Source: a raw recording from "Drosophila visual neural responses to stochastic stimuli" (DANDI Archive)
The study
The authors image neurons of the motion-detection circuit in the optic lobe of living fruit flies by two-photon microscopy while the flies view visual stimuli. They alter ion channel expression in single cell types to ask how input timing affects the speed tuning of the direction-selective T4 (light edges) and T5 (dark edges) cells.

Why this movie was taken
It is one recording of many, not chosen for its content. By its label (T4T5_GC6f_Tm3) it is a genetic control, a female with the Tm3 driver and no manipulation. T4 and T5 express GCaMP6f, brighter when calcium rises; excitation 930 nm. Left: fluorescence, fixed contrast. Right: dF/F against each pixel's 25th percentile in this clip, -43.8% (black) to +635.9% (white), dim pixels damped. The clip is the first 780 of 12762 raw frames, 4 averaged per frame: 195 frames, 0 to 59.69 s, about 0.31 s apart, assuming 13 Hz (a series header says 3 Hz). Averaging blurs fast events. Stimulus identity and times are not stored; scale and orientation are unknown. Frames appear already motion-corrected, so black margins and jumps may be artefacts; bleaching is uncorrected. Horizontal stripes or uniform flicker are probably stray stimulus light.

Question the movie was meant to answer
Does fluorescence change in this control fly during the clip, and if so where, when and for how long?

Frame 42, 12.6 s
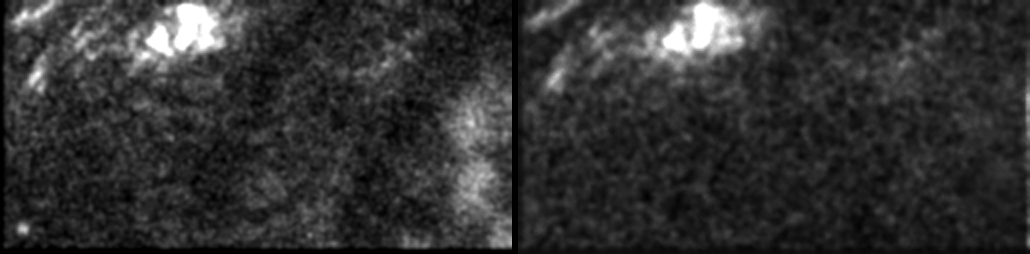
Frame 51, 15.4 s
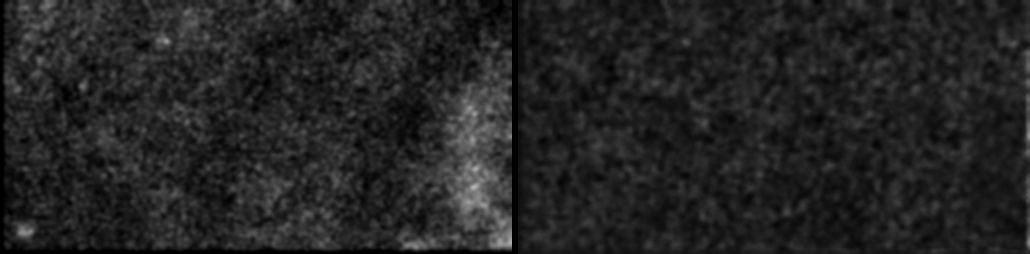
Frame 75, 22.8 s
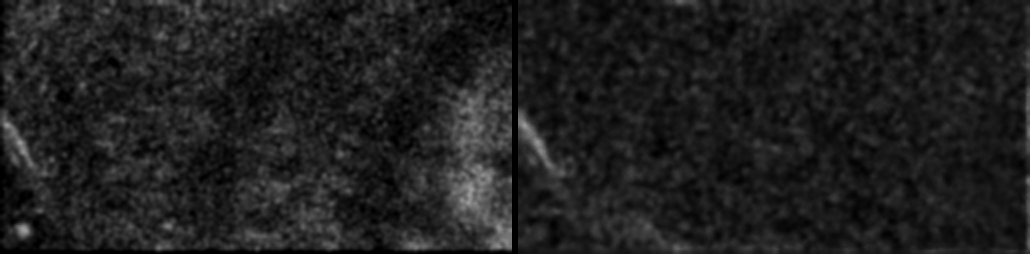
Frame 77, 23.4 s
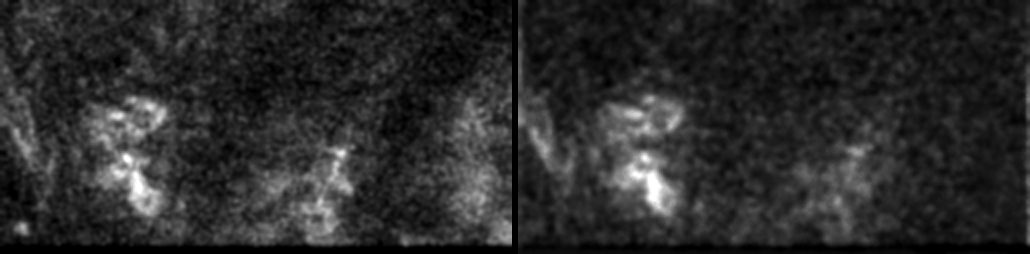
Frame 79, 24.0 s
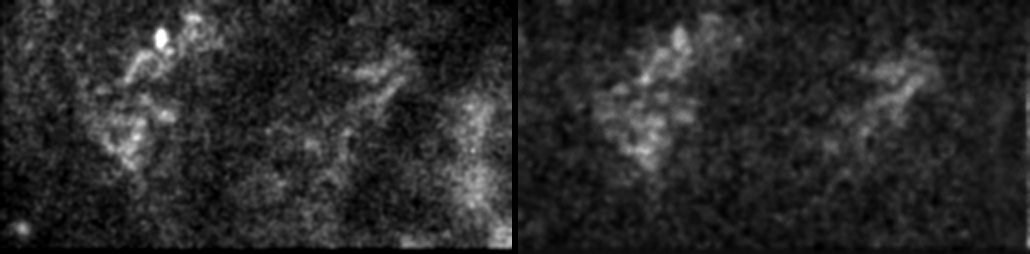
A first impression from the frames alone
Single thin neurites seem to respond to both motion directions, while terminals split into separate bands. A short strand near the corner is lit at 12.6 s in the first-direction light sweep, and a strand at nearly the same place is lit at 33.8 s in the reversed light sweep. Likewise, a curved process at the border lights at 22.8 s, at the start of a probable dark sweep, and what looks like the same process lights at 47.7 s, at the end of the reversed dark sweep. Main-group terminals instead use different bands for opposite directions. If these are single neurites, they are less direction selective than the terminals. The simpler alternative is a bundle of axons of several subtypes, in retinotopic order before they sort into lobula plate layers. Either reading gives a fibre zone with a direction-neutral map next to a direction-sorted terminal zone. A frame shift near 47.7 s weakens that pair.

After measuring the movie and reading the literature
Few fibres answer opposite motions; sorting difference unproven
In one fly, one thin fibre-like strand lit up at one place for light edges moving in opposite directions, but counted one by one the strands beside the motion-cell endings were not clearly less direction-sorted than the endings, and a dark-edge pair noted as one strand was two.

First, what went against the claim. Counted as non-overlapping segments, the fibres are not clearly less direction-sorted than the endings: 7 of 19 fibre and 6 of 41 terminal segments have a low index (p=0.09), and two-way activity is as common in the left terminal band (13 of 23) as in fibres (12 of 19). Neither of 2 testable other movies clearly repeats the contrast. No test that would resolve single fibres could be run.

T4 and T5 cells each prefer one direction of motion and end in four direction-sorted layers of the lobula plate. The first reader saw thin processes beside the endings that seemed to answer opposite directions. The stimulus reading holds: activity climbs the image in sweeps A and B and descends in C and D, and A recurs after 48 s. Stray light stays high after A and C, so these are probably light edges, and B and D dark edges. Opposite directions fill separate bands of endings, cleanly in 2 of 3 other movies overlaid.

The light-edge pair near the corner is partly right. Both responses are well above background, but after registration the lit line in C begins about 6 px beside the line in A and reaches it only in the last two frames. Two hardly resolved neighbours are the natural reading. One other strand, near (100,9), is lit at nearly one place in A, C and the repeat of A, early in A and late in C. That is a count of one.

The dark-edge pair is wrong: the strands lie about 13-17 px apart and each is near its null level in the other sweep.

The median light index is lower in fibres (0.41, N=19) than in the bands (0.61, N=23; 0.66, N=18), but the first interval overlaps. Brightness matching pointed the same way with overlapping segments.

Could processing produce it? In part. Averaging four raw frames, smoothing, one optical plane and residual shifts of 1-3 px all blend neighbours and lower the index. The 60 s excerpt gives one trial of B, C and D. These cannot easily create a thin strand that keeps its place, as at (100,9).

I favour unresolved neighbouring neurites in a tract. Electron microscopy shows T4 axons and cell body fibres mixed in uncrossed chiasm bundles (PMC6797552). The lit strands and their timing are seen; cell type, location and mixing are inferred. What is left as new is only a calcium view of probable chiasm fibres in one fly. 'Direction-neutral map' is not supported. The source paper could not be opened.

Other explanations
1. No fibre-specific effect: fibres are about as sorted as terminals, and the difference is sampling, blur or motion (about 18%). For: p=0.09-0.27 by segment count, two-way fraction equal to the left band (12 of 19, 13 of 23), no clear repeat in 2 movies. Against: median 0.41 against 0.61-0.66, and lower after brightness matching.
2. Single T4 fibres less direction-selective than terminals (about 8%). For: the (100,9) strand (1 strand). Against: no single-fibre resolution; other segments reach 0.5-0.7.
3. Out-of-focus terminal light or brightness responses (about 4%). For: terminals lie at the same image edge as (100,9). Against: thin shape and mirrored timing; activity follows the edge rather than the bright period.
Excluded: the dark pair as one process.

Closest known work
Nearest: PMC6797552 (opened), EM of the second optic chiasm: T4 axons and cell body fibres in bundles, T5 in sheets, uncrossed between medulla and lobula plate. Same: probable location and mixing. Differs: anatomy only. Left as new: a calcium picture of probable fibres there, in one fly, without single-fibre resolution.
PMC5582866 (opened in passages): direction index about 0.8 in every lobula plate layer. Same: sorted terminals. Differs: no fibre measurement in the passages read.
PMC8769539 (opened in passages): GCaMP6f in T4/T5 axon terminals, light and dark edges. Differs: terminals only in the passages read.
PMC5047565 (opened in passages): terminals active in two layers for diagonal motion; relevant to bands lighting together here.
Not opened: PMC12488493, PMC12724164, PMC7240302 (search openings only).

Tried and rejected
Cannot be run here: sparse or subtype-specific labelling, tracing a fibre to its terminal, and repeats of C, B and D (the clip holds one each, and A2 is cut off after 4 frames of its sweep). Those are the tests the single-fibre reading needs.
Global registration gave 1-3 px shifts and did not bring strands into register; registered cross-line positions were used instead. A check returned nothing and was redone as a check. Pixel-wise index is biased low for dim pixels; overlapping segments overstated the contrast and were replaced by non-overlapping ones. The A2 column of a check came out empty through a coding slip, so no zone-wide same-direction repeat was obtained. The strand at (28,47) was dropped: 492 in A but only 177 in A2, below its null of 180, so it did not repeat there. R gave 484 in A and 392 in A2, L 409 and 267, so same-direction repeats also vary. Bright-spot tracking fails in some frames (145, 195).

